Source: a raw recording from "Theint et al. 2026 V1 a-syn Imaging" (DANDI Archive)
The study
Lewy body dementias involve alpha-synuclein aggregates in cortical neurons and impaired visual perception. The authors inject primary visual cortex (V1) of Thy1-jRGECO1a mice with alpha-synuclein pre-formed fibrils, which seed aggregates, or a control solution, and image the awake mice through a cranial window over the following months.

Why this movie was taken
It is one of many sessions collected to compare spontaneous and visually evoked activity between injections and over time. Mouse 598, awake and head-fixed, 2 months after injection; the file does not say which injection. Two-photon imaging of upper-layer V1. jRGECO1a brightens in neurons and their processes when they fire; it does not report aggregates. Left: fluorescence, fixed contrast. Right: dF/F of the same field against each pixel's 30th percentile in this clip, 0% (black) to +60% (white), smoothed; faint flickering grain is photon noise. By protocol, gratings in one of 8 directions appear for 1 s, with 3 s of gray screen between; onsets and directions are not in the file. The clip covers 0 to 59.6 s: 150 frames, 0.4 s apart, each averaging 4 raw frames (10 Hz), an excerpt of a longer recording. Pixels 1.1 µm. Frames were rigidly aligned; motion in depth and bleaching are uncorrected.

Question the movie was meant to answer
How does cortical alpha-synuclein pathology affect spontaneous and visually evoked neuronal activity in V1?

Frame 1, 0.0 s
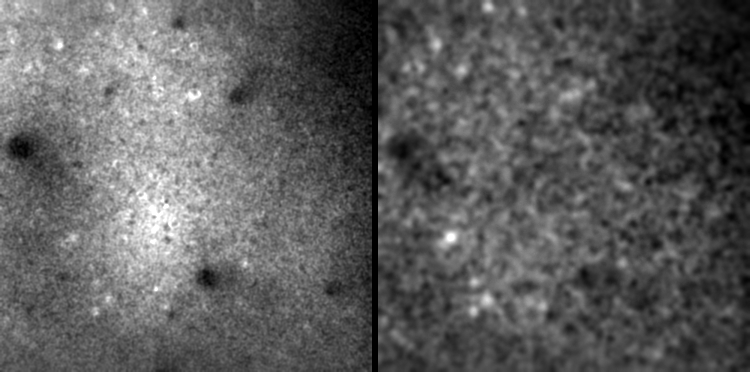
This is a thin sheet of upper-layer visual cortex in an awake mouse, where excitatory neurons sit in a dense neuropil of dendrites and axons. When a neuron spikes, calcium enters through voltage-gated channels and binds jRGECO1a. The rise is fast, and in Thy1-jRGECO1a mice the signal in V1 halves within about 0.1 to 0.2 s after firing, measured under light anaesthesia (PMC6181368). Each 0.4 s frame therefore reports firing in that frame or just before it, rather than single spikes. Neurons in mouse V1 typically fire sparsely, many preferring particular grating directions, while locomotion and arousal change their gain. Seeded alpha-synuclein aggregates could disturb synaptic release or excitability; the recording probes activity, not the aggregates themselves.

Most resolvable cell bodies are quiet now. One compact, probably soma-sized source in the left half of the field is strongly above its baseline, with a few weaker ones below it, so a small subset has probably just fired. The neuropil is modestly raised across much of the field, which could be shared synaptic and axonal activity, though unbleached indicator at the clip's start would look similar. A few cells appear as rings, consistent with indicator in the cytoplasm and little in the nucleus. The dark round gaps are probably blood vessels, which lack indicator and absorb light. Whether this activity is spontaneous or evoked cannot be told from one frame.

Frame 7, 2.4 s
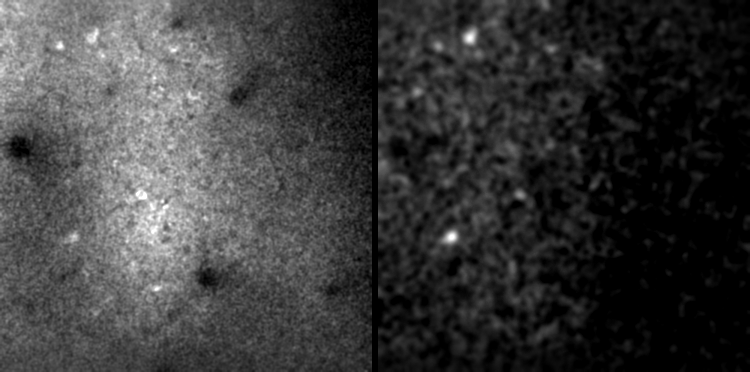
Small, changing sets of neurons fire in turn while the neuropil, which pools many dendrites and axons, makes one broad swing. Its signal is highest at 1.2 s and has lost about 14% by 2.4 s, most on the right. The left cell strongly active at the start faded within 0.4 s, began to rise at 2.0 s and is bright again now, so it probably fired two separate bouts. A cell below the centre flared at 0.4 to 0.8 s and was gone by 1.2 s. Two neurons, one near the top and one farther toward the upper left, came on together with the neuropil peak. The top one fades step by step to 2.4 s, as calcium clearance after a burst would produce, while the upper-left one is still bright.

The neuropil fall is too sudden for bleaching, but jRGECO1a in these mice clears fast enough to follow a drop in shared input within a frame or two (PMC6181368). The vessels and ring-shaped cells keep their outlines through it, so a field-wide loss of input is the simpler reading, although a small depth shift cannot be excluded. Without stimulus times the swing cannot yet be called spontaneous or evoked.

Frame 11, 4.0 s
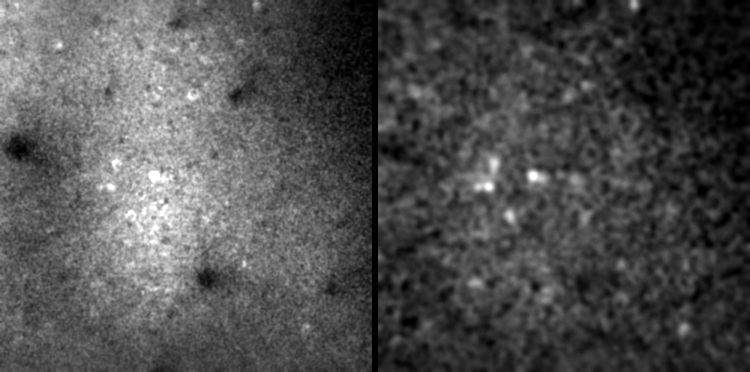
Activity passes from one small group of neurons to another as the neuropil recovers from its low. The left cell is still strongly active at 3.2 s and near baseline at 3.6 s, while the upper-left cell peaks at 3.2 s, keeps about half its signal at 3.6 s and is gone by 4.0 s. Both declines fit the fast calcium clearance of jRGECO1a. At 3.6 s a neuron near the lower right corner and one near the centre appear. By 4.0 s at least three nearby somata have joined the central one, and the lower-right cell is fading. A shared excitatory input could drive such a local group together, but the grating onset is unknown.

The neuropil signal rises to 3.2 s, dips at 3.6 s and is higher again at 4.0 s. These steps are small, a few per cent of the fluorescence, and could be ordinary fluctuations in ongoing input. The vessels and ring-shaped cells hold their places and outlines, so nothing here requires the imaged plane to have moved; the onsets and offsets are best read as firing.

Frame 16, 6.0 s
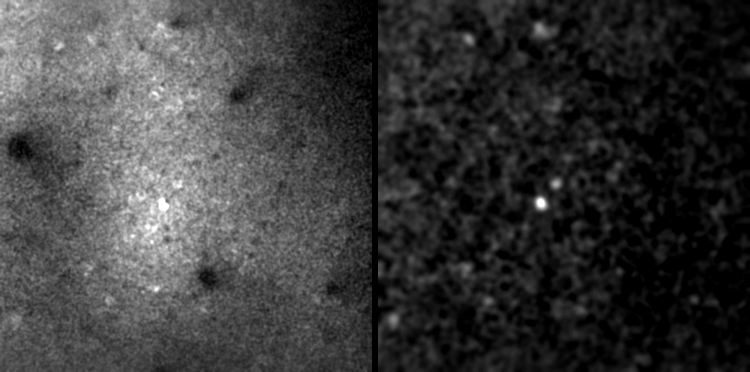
The neuropil makes a second broad rise, highest at 4.8 to 5.2 s, and falls again to a low by 6.0 s, mostly on the right. This comes about 4 s after the first peak, the length of one grating plus one gray interval, so the swing may be a visual response; two peaks cannot prove it. The anatomy does not change with the swing, which argues against the plane moving through different cells.

Neurons fire in turn around it. The group seen at 4.0 s is nearly gone by 4.4 s, with one left member still raised, a collapse that fast jRGECO1a clearance allows. A cell by the upper vessel is raised at 4.4 to 4.8 s, and a central ring-shaped neuron is strongly bright at 4.8 s before its signal falls, leaving a dim ring in the same place. The upper-left neuron that followed the first neuropil peak fires again from 5.2 s and is fading now. Another central neuron is raised at 5.6 s and brightest at 6.0 s, with a weaker cell beside it. These last cells stay active as the neuropil falls, so a field-wide change in gain cannot explain them.

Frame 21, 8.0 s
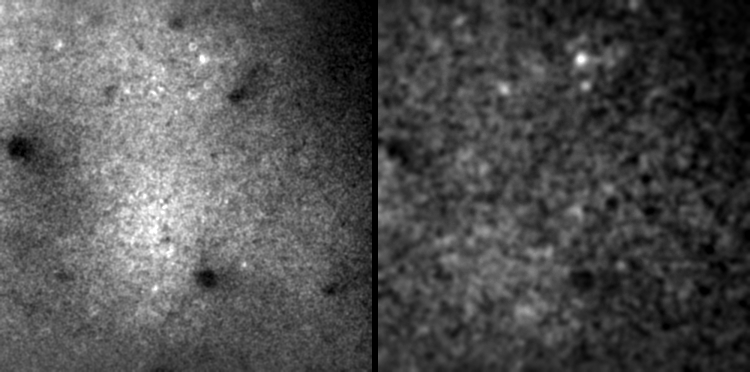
One neuron near the upper vessel fires through the interval between two neuropil rises. It appears at 6.8 s, when the surrounding neuropil is at its lowest, is strongest relative to its surroundings at 7.2 s and declines gradually through 8.0 s, although it still looks bright now because the neuropil beneath it has risen. An onset against the falling background cannot be field-wide gain, and a signal held for more than a second implies repeated spikes. A weaker cell lower in the field is also raised from 7.2 s, while an upper-left pair shows clearly only at 7.2 s.

The central neuron that was brightest at 6.0 s is almost gone by 6.4 s. That is fast, but indicator with a half-decay well under 0.4 s can clear in one frame, so its flash was probably a short burst.

From 7.2 s the neuropil recovers, and by 8.0 s it is raised across most of the field, especially lower left, while two vessels stay dark. Ongoing synaptic and axonal activity, arousal or a grating could each raise it, and the shared signal does not follow the individual somata.

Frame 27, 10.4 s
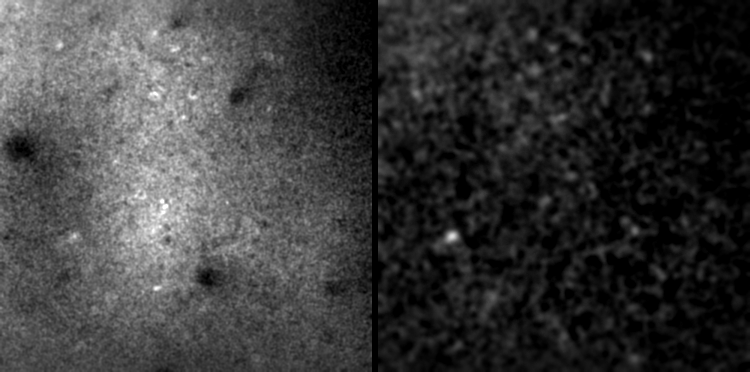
A third broad neuropil rise peaks at 9.2 s, about 4 s after the second and 8 s after the first. The repeat matches the grating cycle of 1 s on and 3 s gray, so shared visual drive to dendrites and axons is now the best explanation. In mouse V1, neuropil answers drifting gratings more reliably than nearby cell bodies do (PMC5519560). The signal then falls within a frame and is lowest at 10.4 s, again mostly on the right, without a change in vessel or cell outlines.

One neuron near the top comes on with the peak, stays bright through 10.0 s as the neuropil falls, and is fading at 10.4 s. It is the same neuron that fired at 1.2 to 2.4 s with the first peak, so it is probably visually driven. A brighter neighbour that came on with it is much weaker by 9.6 s, a shorter burst.

Before the peak, the neuron by the upper vessel fades to a trace at 8.4 s, as its calcium clears, and a central pair and two lower cells flash at 8.4 s. The left-side neuron of the first seconds is newly bright at 10.4 s, against the falling neuropil, so it has probably fired again.

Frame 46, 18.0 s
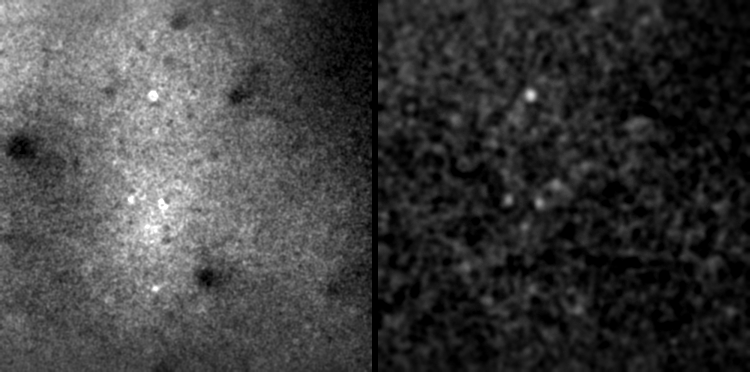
Neuropil and neurons keep following the grating cycle, now more weakly. The neuropil is broadly raised from 11.6 to 13.6 s, highest at the end, and makes only a small peak at 17.2 s. Direction, arousal or adaptation could change how strongly each grating drives it. The lows between the rises deepen on different sides, lower field at 14.4 s and left at 16.8 s, so the shared signal is not uniform across the cortex.

The left neuron of 10.4 s still carries about half its signal at 10.8 s and is gone by 11.2 s, as after a burst. A central group, with a cell by the upper vessel, is active at 11.6 s, and two cells, one on the right and one at far left, are brightest at 12.0 s; these fire before the neuropil is highest. The top neuron that followed earlier peaks is raised again at 13.6 to 14.0 s, another fires upper left at 14.4 s, and the neuron near the upper vessel at 15.6 to 16.0 s.

A ring-shaped neuron near the top is raised from 16.8 s, when the neuropil is at its lowest, and strongest at 18.0 s. Its filled appearance then is display saturation, not a different level of the cell, so sustained spiking is the better reading. Two compact central somata also rise.

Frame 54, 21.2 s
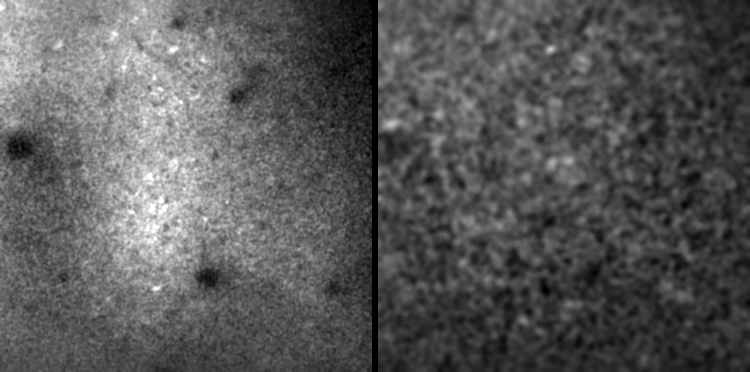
The neuropil receives another strong shared input, peaking at 21.2 s, one 4 s cycle after the small rise at 17.2 s. It is raised across most of the field, more in the upper and left parts. Visual drive by a grating is the likely cause, given the rhythm. Few somata stand out at the peak: a left-edge cell, faint central ones, and the top neuron that has followed earlier peaks, just coming on. Sparse spiking under broad subthreshold and axonal activity would give this contrast.

Most of the bright cells fire before that peak. The ring-shaped neuron of 18.0 s fades at 18.4 s and is at baseline by 18.8 s. A central neuron is strongly active at 18.4 and 18.8 s and keeps a trace at 19.2 s, with a neighbour to its right and another below it following similar courses. A left cell and a central pair come on at 20.0 s. The left cell lasts through 20.4 s and is still faint at 20.8 s, whereas a brighter cell just below it, active at 20.4 and 20.8 s, is gone at 21.2 s. Indicator clearance within a frame can account for both. The central pair sits where cells flashed at 4.0 and 8.4 s, again before a neuropil rise.

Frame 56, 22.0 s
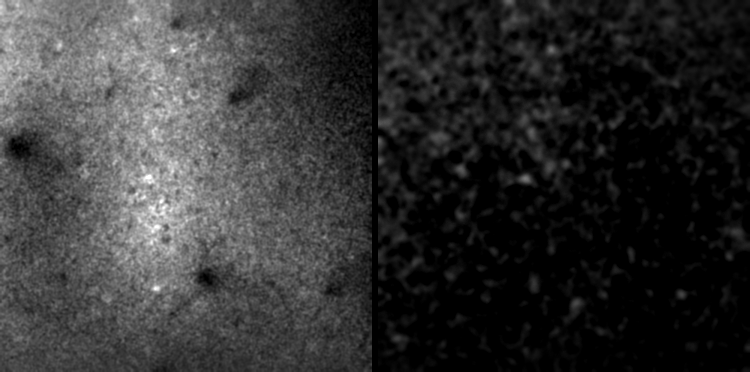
The shared visual response that peaked at 21.2 s is switching off. The neuropil dims at 21.6 s and by 22.0 s is at or below baseline across most of the field, staying slightly raised only toward the upper left. Input that ends within a few hundred milliseconds, followed by fast jRGECO1a clearance, is enough for this course; ending below the level before the rise may mean that inhibition outlasts the excitation. The vessels and ring-shaped somata keep their outlines, so a shift in depth is not needed.

The neuron near the top, already raised at 21.2 s, is strongest at 21.6 s and still above its surroundings at 22.0 s. It outlasts the neuropil, as it did after the peaks at 1.2 and 9.2 s, so it appears to respond repeatedly to the same event in the cycle. A neuron in the lower-left corner follows the same course, brightest at 21.6 s and weak now, while another lower-left cell is raised only at 21.6 s. A central soma emerges at 22.0 s, partly because its surroundings have dimmed, so it need not have fired anew.

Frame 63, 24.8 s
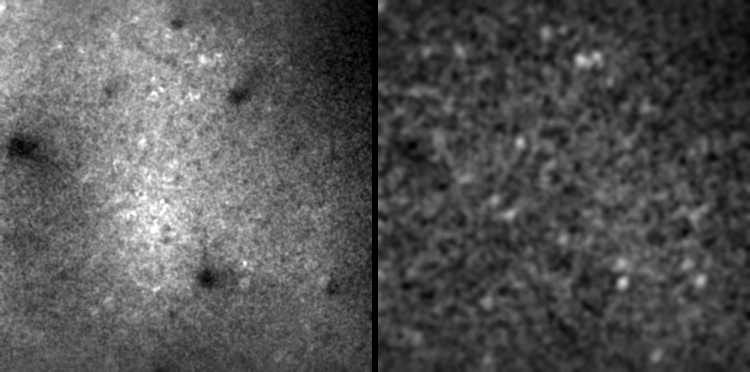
A deep low in shared activity follows the visual response, and then the next cycle begins. Neuropil and somata both sit below baseline at 22.4 and 22.8 s, about 1.6 s after the peak, while vessels and ring-shaped cells keep their outlines and one small lower-field spot stays bright without a rise in dF/F. Inhibition or withdrawal of input after the grating could silence the network this way; increased blood volume, which absorbs light, might deepen the low. Motion is not excluded but leaves no structural sign.

The neuropil recovers by 23.2 s, first in the lower field, where a ring-shaped neuron fires. By 24.0 s another just below it is bright instead and is only faint at 24.4 s, as after a brief burst.

Near the top, a ring-shaped cell is active at 24.4 s, and two adjacent somata at 24.8 s; with fast clearance this can be one burst following another. Several cells right of the lower vessel also stand out then, as the neuropil rises almost evenly to a new peak, 3.6 s after the last. A grating probably drives the shared rise, and these cells may be among those it recruits.

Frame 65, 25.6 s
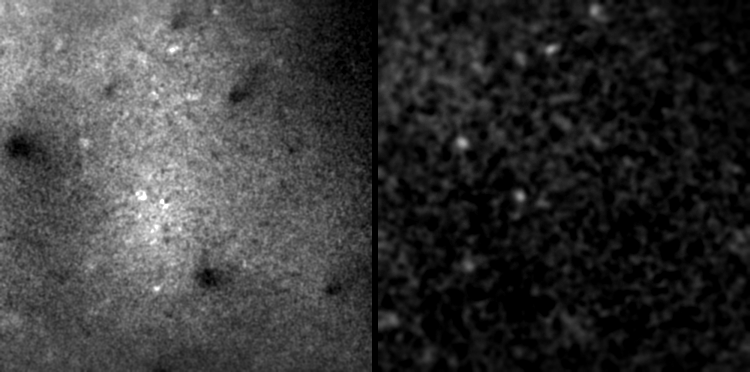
As the visually timed neuropil rise subsides, one set of neurons hands over to another. Most of the cells right of the lower vessel that stood out at 24.8 s have lost their signal by 25.2 s, with the brightest reduced to a trace, and the adjacent top pair is gone too. Brief bursts that clear within a frame would do this, since jRGECO1a decays faster than the frame interval. By 25.6 s the neuropil is near baseline in most of the field, highest toward the upper left, about 0.8 s after its peak.

A left neuron, a central ring-shaped neuron and two cells near the top strengthen against this fall. All four were already slightly raised at 25.2 s, so field-wide gain cannot explain them, and the vessel and cell outlines give no sign of refocusing. The lower of the two top cells is the one that followed the peaks at 1.2, 9.2 and 21.2 s, and the left neuron was also weakly active at 9.2 s. Recurrence at the same point in the cycle suggests that they are visually driven, with firing that starts with the neuropil rise and outlasts it.

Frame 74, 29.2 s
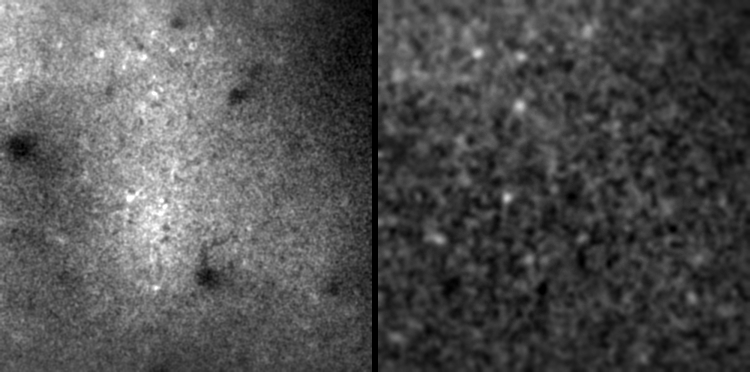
Several neurons outlast the shared response before the next one arrives. The left neuron that strengthened at 25.6 s is brightest at 26.0 s, when nearly all the neuropil is below baseline, and is fading at 26.4 s; one near the top edge does the same. A lower-left neuron is bright at 26.8 s, weaker at 27.2 s and still faintly raised at 28.0 s, when almost everything else is dark. A decline over more than a second, longer than jRGECO1a decay alone, implies that it kept spiking at a falling rate.

The central ring-shaped neuron loses its excess at 26.4 s, has it again at 26.8 s and is dim by 27.2 s, while its ring stays visible in place. Two brief bursts fit this, and the persistent ring argues against loss of focus.

The neuropil has lows at 26.4 and 27.6 s with a partial recovery between, then climbs by 28.8 s and peaks at 29.2 s, most toward the upper left, in time with the grating rhythm. Several compact upper-left and central somata appear with it, so shared visual drive has probably recruited them. The vessels, including the thin branch of the lower vessel, show no matching change.

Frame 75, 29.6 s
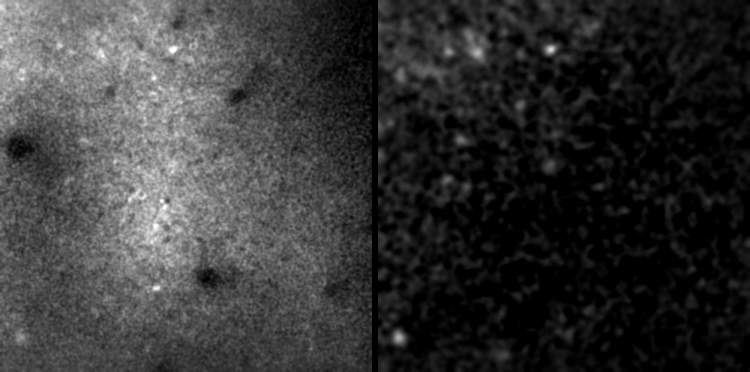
The shared visual response is ending while a few neurons keep firing. The neuropil falls to near baseline across most of the field within 0.4 s of its peak, staying raised mainly toward the upper left. The lower vessel's thin branch and the upper-right vessel look the same before and after, so this is better read as loss of synchronous input than as a shift in depth. One central neuron loses its signal completely and another, higher up, leaves a trace, both compatible with fast calcium clearance.

Two neurons strengthen against this fall, one near the top and one in the lower-left corner. Both were faint or just starting at 29.2 s, so field-wide gain cannot explain them. The same two brightened together at 21.6 s, also one frame after a neuropil peak, so they probably respond to the grating with a similar delay. An upper-left soma stays raised, continuing the firing that began with the peak. The repeated pairing is the clearest sign so far that identifiable neurons, and not only neuropil, carry a visual response.

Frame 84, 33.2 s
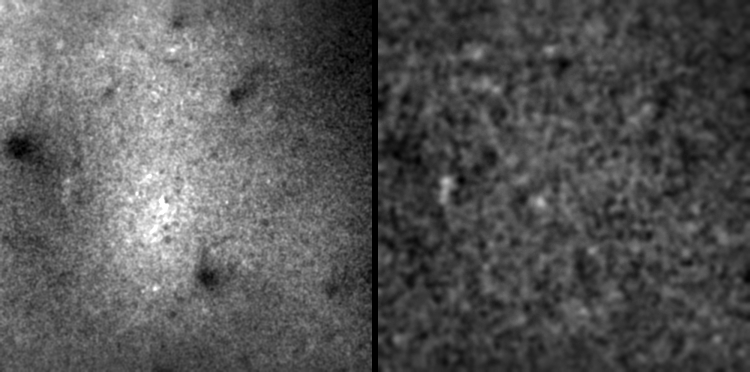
Two central neurons fire strongly in the interval between neuropil peaks. The top and corner cells of 29.6 s fade by 30.0 s and are gone at 30.4 s, when nearly everything is below baseline and a neighbour of the top cell flashes instead. A lower central cell follows at 30.8 s.

A ring-shaped neuron near the centre is in view at 30.8 and 31.2 s without a clear rise. It becomes very bright at 31.6 s together with another neuron to its right, and both remain raised at 32.0 s. The ring-shaped cell is fading at 32.4 s and at baseline by 32.8 s. Its filled appearance is display saturation; the ring is visible in the same place before and after, so this is a burst of spikes lasting several frames rather than a change in focus. A bright cell was seen at this site at 4.0 and 20.0 s, also before a neuropil rise, so it may prefer the gray interval or the end of the previous stimulus.

The neuropil then rises almost evenly within 0.4 s to a peak at 33.2 s, exactly 4 s after the last, with a left pair and a central soma above it. Shared visual drive is the likely cause.

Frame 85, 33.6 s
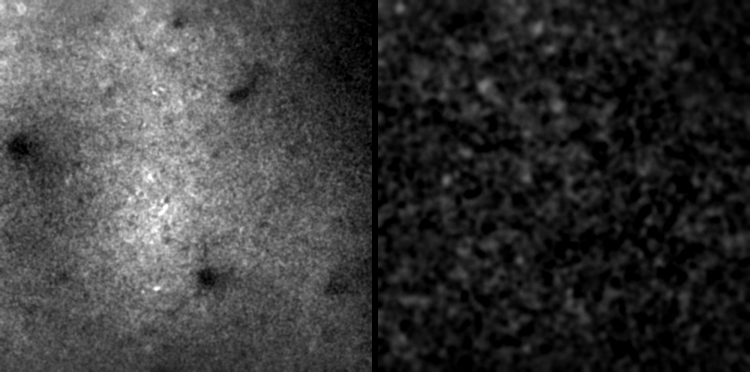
The shared visual response that peaked at 33.2 s ends within 0.4 s. The neuropil loses about 10% of its fluorescence across the field, leaving only a slight rise toward the upper left. jRGECO1a in these mice clears fast enough to follow such a drop once synchronous input stops (PMC6181368), and similar falls have followed the earlier peaks at the same point of the grating cycle, so a shift in depth is not required.

The central soma raised at 33.2 s loses its excess, consistent with one short burst. In the left pair, the upper member keeps a faint trace while the lower is lost, which could reflect slightly later or longer firing in the upper cell. The top neuron that follows many neuropil peaks is only weakly raised this time. A response that varies between cycles would fit direction tuning or changing arousal, but the directions shown are unknown. A few upper-left somata are also weakly above baseline, with no convincing new burst.

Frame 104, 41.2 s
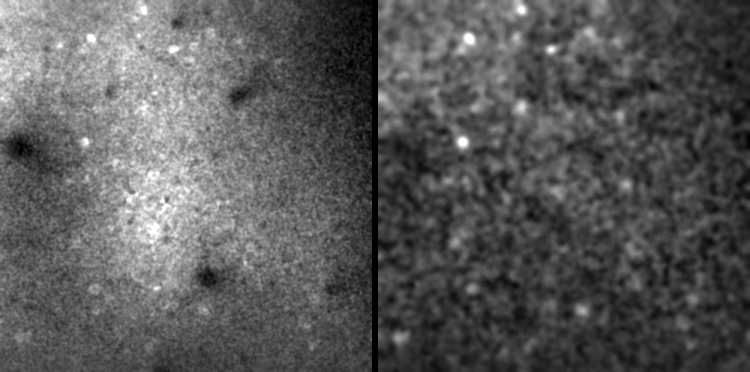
After a long low, the cortex produces its strongest shared rise since the opening seconds, preceded by a burst in a central group. The whole field is below baseline at 34.4 to 34.8 s and again at 35.6 s. Between them, at 35.2 s, the neuron to the right of centre that fired at 31.6 s flashes brightly against the dark neuropil. The next visually timed peak, at 37.2 s, is small, and the right side is least depressed at 36.0 and 38.8 s, so the strength and spread of shared input vary from cycle to cycle.

At 40.0 s a pair of adjacent central neurons is by far the brightest, with several weaker cells lower right and one upper left active beside it. The left member of the pair is the ring-shaped neuron of 31.6 to 32.0 s. It stays raised through 40.8 s and its partner reappears then, so they probably fired for about a second before both fell silent at 41.2 s.

Their silence coincides with the neuropil peak at 41.2 s, 4 s after the last and strongest toward the upper left, when left, upper-left and top neurons come on instead. One set of cells thus seems active between visual responses and another during them.

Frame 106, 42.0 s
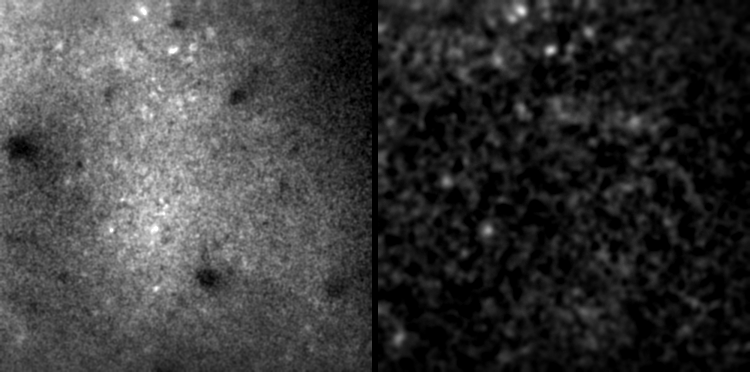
Two neurons near the top remain active for at least 0.8 s and outlast the shared visual response. Both are raised at 41.2 s and at least as strong at 42.0 s, although the neuropil has fallen close to baseline across most of the field. Because jRGECO1a clears in a fraction of a second, holding the signal this long needs continued spiking rather than slow decay. The lower of the two is the neuron that has followed many earlier neuropil peaks.

Other cells recruited with the peak respond more briefly. The upper-left neuron is weak by 41.6 s, and the left neuron keeps about half its signal at 41.6 s and a trace at 42.0 s. The lower-left corner neuron, which accompanied the top one at 21.6 and 29.6 s, rises after the peak, strongest at 41.6 s and still raised now. Such differences in duration could reflect tuning, adaptation or recurrent excitation. A left-central soma appears only at 42.0 s, probably a short burst.

The vessels show no consistent change as the neuropil dims, so there is no clear sign that the plane moved.

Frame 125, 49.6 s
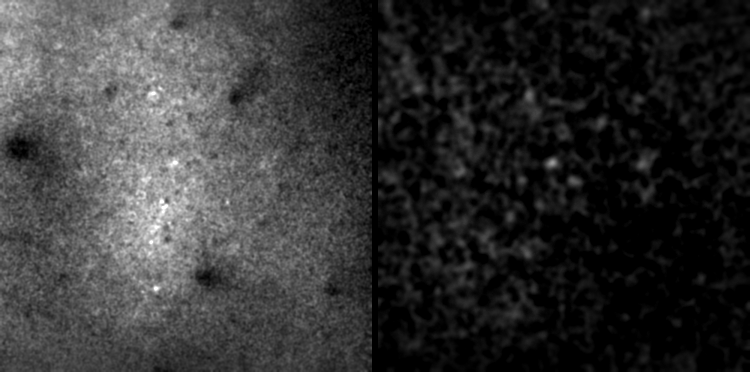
One neuron near the top fires for about 3 s, the longest bout in the clip so far. It is still strong at 43.6 and 44.0 s, nearly 3 s after its start at 41.2 s, and fades at 44.4 s. Repeated spikes must sustain it, well beyond the 1 s that a grating lasts, so internal state or recurrent input probably contributes. A second cell above it peaks at 42.4 s, and a neuron right of centre fires strongly from 42.4 to 43.2 s while the left field is dark. The left-central soma of 42.0 s does not persist.

The neuropil peaks again at 45.2 s, 4 s after the last, but modestly, and then falls to its deepest low at 46.4 s, when no soma stands out. Stimulus-linked inhibition could help silence the field; its suddenness rules out bleaching. The lower field recovers first at 47.2 s.

An upper-left neuron then fires from 47.6 to 48.8 s, between visual responses, as it also did around 40.0 s. By 49.6 s it is quiet, and a central soma and fainter neighbours rise modestly. A ring-shaped cell above them also begins to brighten.

